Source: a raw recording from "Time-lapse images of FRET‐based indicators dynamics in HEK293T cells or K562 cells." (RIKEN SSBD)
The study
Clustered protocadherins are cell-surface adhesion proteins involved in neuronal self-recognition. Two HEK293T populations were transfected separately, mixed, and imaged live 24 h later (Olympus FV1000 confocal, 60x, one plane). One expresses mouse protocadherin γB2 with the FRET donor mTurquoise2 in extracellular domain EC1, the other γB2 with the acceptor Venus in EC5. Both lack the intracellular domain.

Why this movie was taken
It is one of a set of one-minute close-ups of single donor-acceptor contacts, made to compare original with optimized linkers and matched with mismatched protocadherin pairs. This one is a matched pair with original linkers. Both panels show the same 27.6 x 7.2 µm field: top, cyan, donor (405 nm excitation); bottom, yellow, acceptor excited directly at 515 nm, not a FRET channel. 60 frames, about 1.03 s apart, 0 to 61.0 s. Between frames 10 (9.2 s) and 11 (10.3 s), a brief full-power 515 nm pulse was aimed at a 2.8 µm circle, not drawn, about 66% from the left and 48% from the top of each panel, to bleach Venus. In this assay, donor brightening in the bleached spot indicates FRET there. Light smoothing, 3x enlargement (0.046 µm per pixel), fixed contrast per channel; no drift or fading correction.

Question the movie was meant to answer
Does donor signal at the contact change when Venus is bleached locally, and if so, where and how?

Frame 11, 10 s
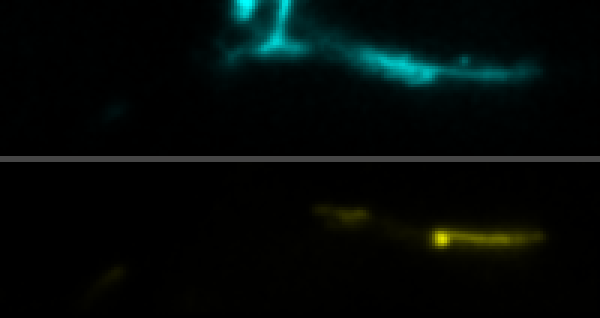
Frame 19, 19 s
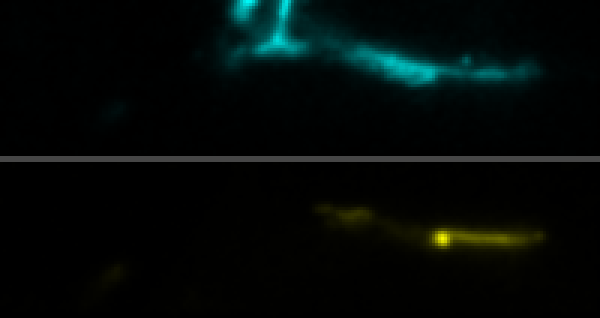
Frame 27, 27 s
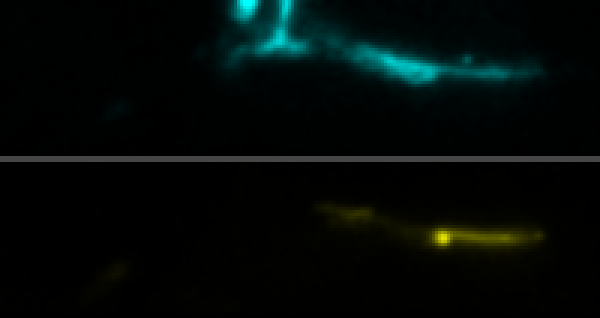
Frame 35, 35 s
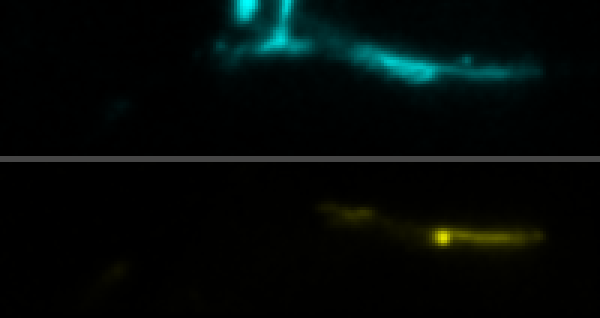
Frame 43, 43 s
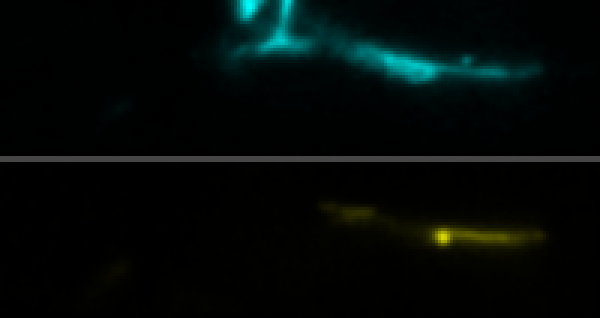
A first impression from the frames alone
Acceptor-cell γB2 barely exchanges across the bleached contact despite lacking its intracellular domain. Seen: the Venus gap remains for about 51 s. It rises from about 7% to 10% of its old level within about five seconds and then stays flat. The edge beside the Venus focus stays abrupt, and only the flank edge softens slightly. Known: an untethered membrane protein would normally spread over micrometres in this time, and trans bonds plus cis arrays can trap protocadherins. Inference: extracellular assembly alone may immobilise most γB2. If edge spreading stayed below about 0.3 µm in 50 s, one-dimensional diffusion would be of order 0.001 µm²/s or slower. That bound is an estimate from an assumed spread, not a fit. A limited unbleached supply could lower the plateau, but it would not by itself keep the edges sharp.

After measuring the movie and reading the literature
Most tailless protocadherin stays put in cell contacts
In six of six cell contacts, a bleached patch of a fluorescent adhesion protein regained only 3 to 15 per cent of its lost signal in about 50 seconds, although the protein lacks the inner part that could anchor it inside the cell; why it stays put was not tested.

The test that would decide the cause is missing: no bleach of free membrane, mismatched pairs, binding-dead or full-length γB2 was available. What follows is therefore firm on the behaviour and inferential on the reason.

Clustered protocadherins bind partners on a neighbouring cell through their extracellular domains. This γB2 lacks its intracellular domain, so it cannot use that part to hold on to the cell's interior. A freely moving membrane protein should refill a 2.8 µm bleached patch within tens of seconds.

It mostly does not. In the main movie Venus falls to 7% and regains only 4% of what was lost, most of it within about five seconds. The edge by the Venus focus does not widen; the flank edge softens slightly. The same holds in six of six contacts, with 3-15% regained in about 50 s. Treated as one population, γB2 has a diffusion limit of 0.0013-0.0032 µm²/s in five contacts and 0.0126 in the sixth. Injected motion of 0.003 or more was recovered by the fit.

Several measurements limit this. Four of twelve edges broaden by more than the fit error, and the main flank does by one of two drift corrections. A mostly immobile population with a mobile minority, roughly 10-30% and up to half in one contact depending on the assumed speed, fits about as well. The finding is thus 'most stays put', not 'all is fixed'. Donor brightening stays local in all six, keeping 91-121% of its early excess, which fits little replacement of bleached partners. In one movie, off-contact Venus in the circle, probably intracellular, recovers from 35% to 57%; the others show no such clear control.

The best explanation is the protein's own adhesive assembly. A relative, tailless γB4, forms ordered arrays between HEK293 cells. Tailless E-cadherin, by contrast, becomes more mobile at junctions. Pulse damage, confinement in a tight contact or cis tethering to other proteins remain possible. The bonds are not permanent: calcium removal lowers FRET within a second.

The source paper's Fig. 2d caption says Venus was plotted over time in example contacts, but its text, as far as read, uses bleaching only for FRET efficiency. I found no mobility measurement for a tailless clustered protocadherin at contacts. What is new is modest: a mobility bound in six live contacts, waiting for the same bleach on free membrane.

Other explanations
1. Non-specific confinement in a tight contact or by the membrane skeleton (about 0.17). For: about 31% of an E-cadherin mutant without EC1 and tail is immobile at junctions. Against: that leaves most of it mobile; here 85-97% is not replaced.
2. Light damage or crosslinking by the full-power pulse (about 0.13). No control excludes it. For: crosslinking raises E-cadherin's immobile fraction. Against: sharp edges need the less-exposed flank to stay put too; off-contact Venus in the circle of Pre_05 rises 0.35->0.57, but in 1 movie of 6 only, and it may be another pool.
3. Tethering in cis by endogenous HEK293T proteins (about 0.1). Untested.
4. Exhausted supply as sole cause (about 0.03). Against: bright Venus remains beside the gap and most edges barely spread.
The early 2.6-7% gain: small fast or out-of-focus pool, or reversible fluorophore darkening (a known FRAP artefact; Venus not tested there). Not separated.

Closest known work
Nearest in method: PMC4728362 (opened): FRAP of E-cadherin; deleting the tail lowers the immobile fraction from about 60% to the non-functional level (about 31-35%) and speeds recovery. Same: tailless cadherin-family protein at contacts. Differs: another protein and cells, opposite outcome.
Nearest in biology: PMC11830823 (opened): γB4 without its intracellular domain forms a stable ordered zigzag between HEK293 cells; full-length does not. Differs: fixed or frozen EM, no FRAP matched.
Source: PMC8593154 (opened): same constructs and assay; mobility not discussed.
PMC4169462 (opened): photoswitching in FRAP. PMC3847041, PMC10544333, PMC4660814 (searched within; no mobility passage matched). PMC5106212, PMC8901172 (abstract only): cis/trans assembly structures.
Left as new: a mobility bound for tailless γB2 at live contacts.

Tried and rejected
Drift as the cause: donor- and acceptor-based corrections give the same conclusion. Imaging fade masking recovery: corrected; raises the main plateau only to 0.117. Insensitive method: rejected by injected diffusion. Supply exhaustion as sole cause: see rivals. Processing: the light smoothing (0.8 raw px, 0.11 µm) sets a floor on edge width, but cannot create a lasting gap; there is one optical plane, no projection or averaging; files are whole one-minute series, cropped by the acquisition. Some pre-bleach pixels reach display maximum (0.08-0.13% in the four movies measured), too few to flatten the gap. Withdrawn from my first report: 'less than about 10% exchanged' (two of six exceed it: 0.106 and 0.154); 'donor undiminished in all six' (it falls 4-9% in three); 'mobile fraction at most 13-16%' (depends on D). First profile script failed.

